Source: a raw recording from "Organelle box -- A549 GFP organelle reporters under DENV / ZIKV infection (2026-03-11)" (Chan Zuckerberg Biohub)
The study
Live A549 human lung adenocarcinoma cells, each well carrying one GFP-tagged organelle marker, are imaged in 3D every 6 h on a spinning-disk confocal, in two uninfected wells, one with Dengue virus and one with Zika virus. Filming began a few hours after virus was added to the infected wells; no dose is given.

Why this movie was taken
It is one of 18 uninfected control fields for this marker (wells A1 and B1; this is B1), for comparison with nine Dengue and nine Zika fields. It was not chosen for what it shows and may be uneventful. Left: GFP-tagged MAP1LC3B, a marker for autophagosomes, as a maximum projection that may not span the cells' whole depth; gamma 0.7, fixed contrast, brightest parts can saturate. Right: label-free phase, one plane. There is no nuclear, membrane or infection channel. Scale 0.353 µm per pixel. Only four frames, at 0, 6, 12 and 18 h after the first, so cells can move, divide or detach unseen between them. Bleaching, drift and focus are uncorrected; fields of one well may overlap.

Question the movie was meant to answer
Without virus, how do the MAP1LC3B signal and the cells' number, shape and arrangement compare across the four time points, if they change at all?

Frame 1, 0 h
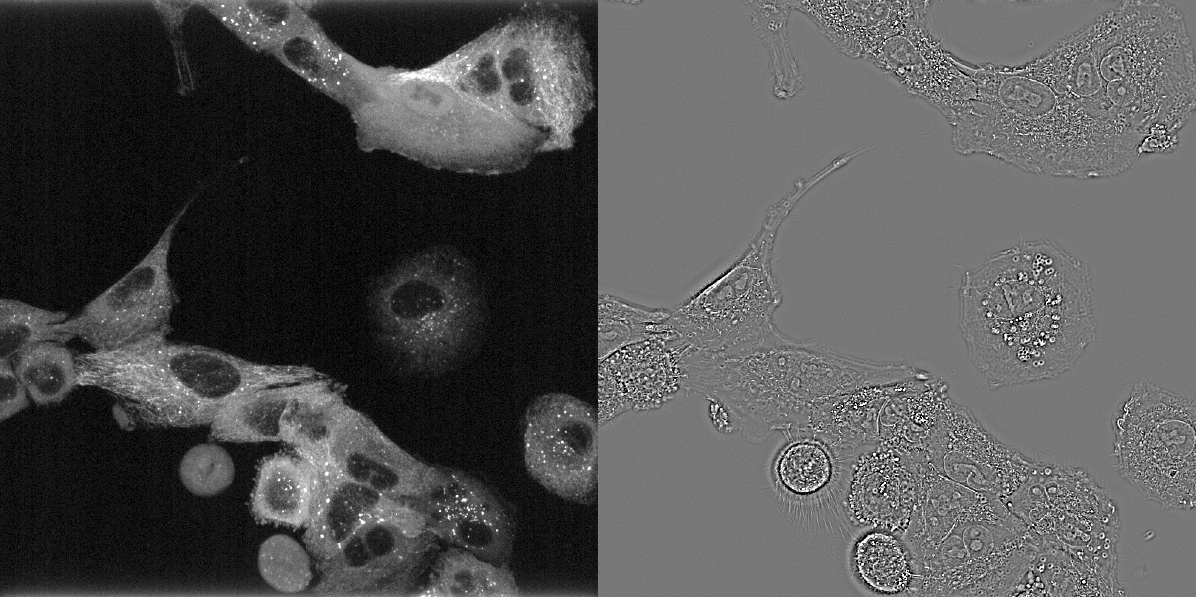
These A549 cells carry GFP on MAP1LC3B (LC3), which has two main pools. Soluble LC3 fills the cytosol, and on starvation, damage or basal turnover part of it is coupled to lipid on forming autophagosomes, which later fuse with lysosomes. Puncta therefore report autophagosome-like structures, but their number reflects formation minus clearance, not flux. Flaviviruses are known to engage this pathway, so this uninfected field shows how much LC3 and cell arrangement vary without virus.

At 0 h the cells are adherent in loose chains and islands covering a bit over a third of the substrate, so they have room to spread and divide. Most LC3 is diffuse and largely excluded from nuclei, with puncta ranging from few to many per cell, consistent with uneven basal autophagy; a flat, LC3-dim cell at the island's right end is among the richest. In the elongated cell of the left-hand chain and the upper-right cell LC3 also traces fine filaments, probably microtubules, which LC3 is known to bind. Two rounded cells have smooth LC3, few faint puncta and no visible nuclear outline, so both may be in mitosis, when LC3 puncta fall in other cell lines [PMC5129964]. One has a dark central slit, perhaps a metaphase plate excluding GFP, and retraction fibres in phase. Several cells appear to have two or more nuclei or lobed ones. The isolated flat cell has dim diffuse LC3 but a cluster of fine puncta beside its nucleus; its many larger phase-visible vesicles reach well beyond that cluster, so most are probably not autophagosomes.

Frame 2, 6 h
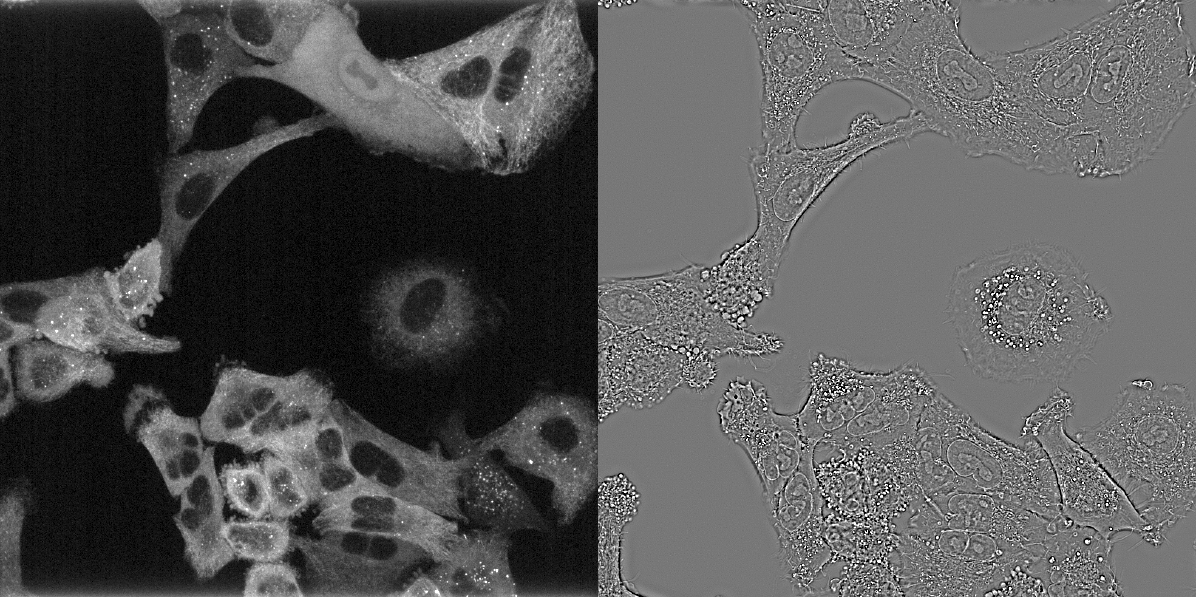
Over these six hours the cells rearrange much more than their autophagosomes do. The left-hand chain has come apart from the lower island, leaving open substrate between them, while the cell with the long upward process has probably migrated along it, its nucleus about 37 µm further on, and now bridges to the upper group. The cell at the right edge has joined the island.

Both rounded cells are gone. Flat cells with smooth, puncta-poor LC3 now lie near the site of the one with the slit, several with multiple or lobed nuclei, perhaps from imperfect chromosome segregation or cytokinesis. At the other's site sit compact, LC3-bright cells with beaded edges, where one such cell stood beside it before. Both outcomes fit division followed by respreading to different degrees, though unseen detachment and migration are possible.

LC3 puncta still differ cell by cell and do not simply follow shape: few in most spread island cells, more in some compact ones, whose brightness partly reflects thickness, but most numerous in the flat, LC3-dim cell at the island's right end, which was already rich in them. The upper-right cell still shows LC3 filaments. Nuclear exclusion is not universal: its neighbour has a nucleus about as bright as its cytosol at both times. The isolated cell has lost most of its bright puncta, perhaps through clearance, though a focus change could contribute, while its outer phase-visible vesicles have drawn into a ring around the nucleus.

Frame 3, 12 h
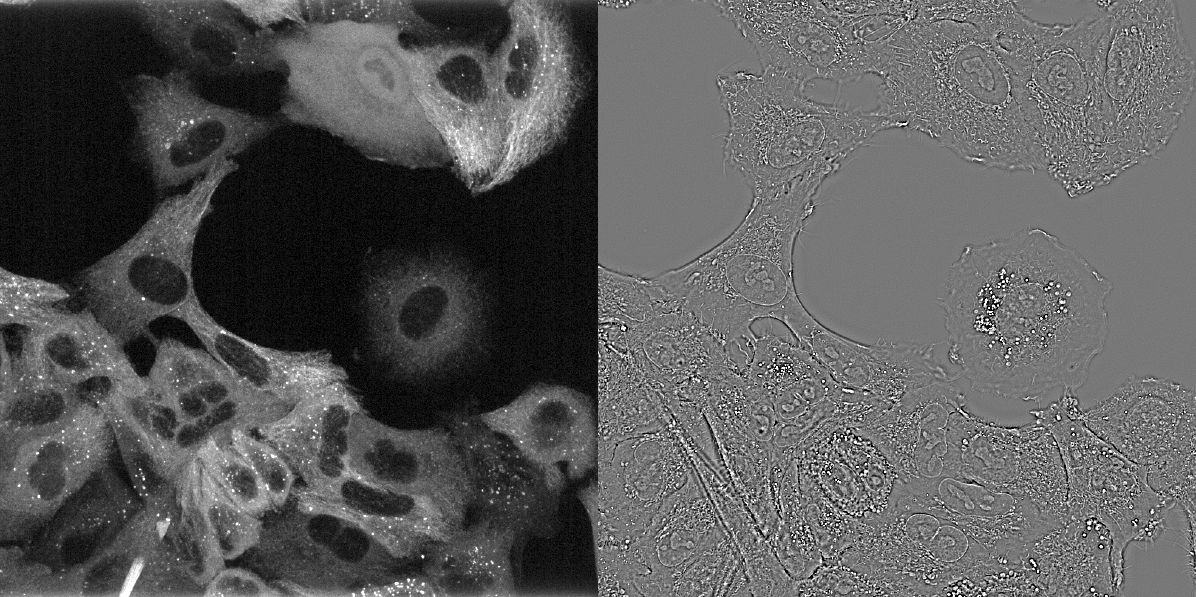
The two cell groups that had parted on the left have rejoined, and flat cells now fill the open substrate between them, raising coverage of the field from about 45 to 58%. Spreading and migration, including from beyond the field edge, probably closed the gap; division may have contributed, but six-hour gaps hide it and no clearly mitotic cell is visible now. The bridging cell has probably stayed next to the upper group, where a cell with a nucleus only slightly larger than its own now lies. The cell now stretched between it and the left-hand sheet has a much larger nucleus (about 275 against 165 µm² in the bridging cell before), so it more likely came from the sheet or elsewhere. A clustered-nucleus cell in the island appears to persist, so its odd nuclei do not prevent survival.

The ruffled, compact cells on the left are no longer recognisable, and the island's compact pair has lengthened with smoother LC3 outlines, though phase still shows a granular, beaded rim. LC3 puncta are now easily seen across several spread left-hand cells, but flattening and newcomers could explain this without more autophagosome formation. A cell at the lower edge is packed with bright LC3 grains among phase-visible vesicles; it lies partly outside the field, so its earlier state is unknown. The intensely bright sliver near the same edge may be a thin, compressed cell or debris.

The cell with LC3 in its nucleus keeps it, suggesting a stable cell-specific trait. The two nuclei beside it now seem to lie in separate cells. The isolated cell stays LC3-dim and puncta-poor, its vesicles still around the nucleus.

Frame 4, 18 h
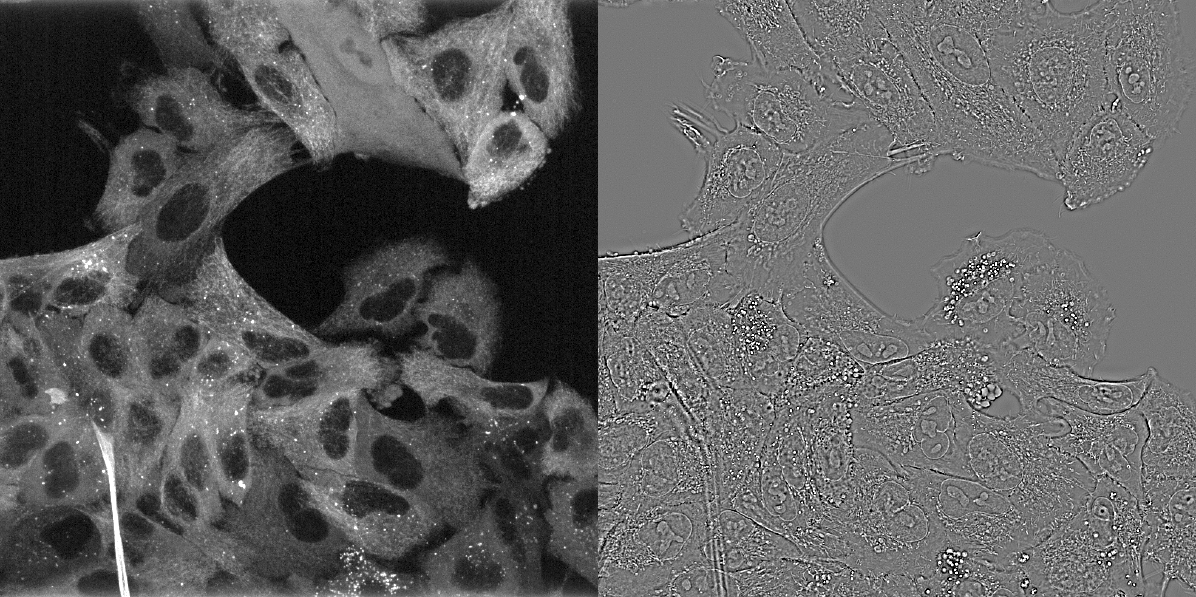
The uninfected cells are still growing: the isolated cell has probably divided. Two nucleated cells now occupy its site, each with a smaller nucleus (about 180 and 190 against 235 µm²), and phase-visible vesicles lie in both, more in one than the other. Inheritance from one mother fits this better than a newcomer, though mitosis went unseen. The pair now touches the island, ending its isolation. Near the upper group, two cells with nuclei of about 140 and 150 µm² lie where one of about 200 µm² lay, perhaps a second division.

Elsewhere the sheet is more crowded, with more nuclei, and cells cover about 72% of the field. The large-nucleus cell that had linked the sheet to the upper group has shifted up toward that group. A compact, LC3-bright cell at the upper-right tip may be a daughter of the filament-bearing cell. The cell with nuclear LC3 has narrowed but keeps that distribution.

LC3 remains mostly diffuse, with uneven puncta. One left-hand cell has a cluster beside its nucleus. The cell at the lower edge is still packed with bright LC3 grains and now shows a nucleus, so it is probably alive; only some grains lie among its phase-visible vesicles, so they could be autophagosomes or autolysosomes. These are local features, and bright puncta per covered area are no more frequent than six hours earlier, so without virus the population mainly spreads, moves and becomes denser, with no field-wide rise in autophagosomes seen.

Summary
GFP-LC3 moves between a soluble pool and autophagosome membranes, so each cell's puncta reflect formation minus clearance. These uninfected A549 cells keep most LC3 diffuse, with uneven puncta, while they spread, move and multiply. At 0 h they form loose chains and islands, with two rounded cells, both possibly in mitosis. By 6 h both are gone; flat cells lie near one site and compact, beaded cells at the other, and the left-hand chain has separated from the island. By 12 h spread cells fill that gap; some show clear puncta, but flattening and new arrivals could explain this. By 18 h the lower sheet is crowded, two cells occupy the isolated cell's site, probably its daughters, and another pair near the upper group may be a second division. LC3 also lies along filaments in some cells, most clearly the upper-right one, probably on microtubules; these are not autophagosomes. The straight, very bright strand at the lower edge at 12 and 18 h may be debris, so it says little about autophagy.

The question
The movie answers this partly. All four frames show that cell arrangement changes much more than LC3. Cells cover about 37, 45, 58 and 72% of the field in turn, and visible nuclei rise from about 25 at 0 h to about 40 at 18 h, through some mixture of division and entry from outside. Loose groups become a denser lower sheet, and compact, beaded cells give way to flatter or tightly packed ones. LC3 stays mostly diffuse: its typical brightness in covered areas changes by less than about a tenth, and bright puncta per 1000 µm² of cell area go from about 22 to 16, 18 and 15, so there is no field-wide rise. Three other uninfected fields, one in the same well and two in the other, also gain coverage without ending with more bright puncta per area. The cell packed with bright grains at the lower edge at 12 and 18 h is local. Puncta per cell were not counted, projection depth, focus, bleaching and cell thickness could alter these values, and these few fields cannot represent all controls. Autophagic flux cannot be judged.

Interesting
1. One upper cell has nuclear LC3 about as bright as its cytosol in all four frames, while most cells exclude it, and its LC3 is unusually smooth. GFP-LC3 can be enriched in nuclei in other cell lines, and free GFP spreads equally between nucleus and cytoplasm [PMC2843706], so its LC3 may be regulated differently or cleaved to free GFP. I am confident of the pattern, not the cause. Staining endogenous LC3 and sorting such cells for immunoblotting would help.
2. Several cells have clustered or lobed nuclei, prominent at 6 h and still present at 12 h. Faulty segregation or cytokinesis is possible, but lobing or overlapping cells could mimic it. I am moderately sure some are abnormal. A DNA and membrane label filmed every few minutes would show their origin and fate.
3. The isolated cell begins with about 40 bright LC3 puncta beside its nucleus and has about 15 at 6 and 12 h, perhaps through clearance, though focus may contribute. Its larger phase-visible vesicles draw in around the nucleus by 6 h and are shared unequally between the probable daughters at 18 h. They could be lipid droplets, endolysosomes or lamellar bodies. Division is likely, the vesicles' identity unknown. Lipid and lysosome dyes with faster imaging would test both.

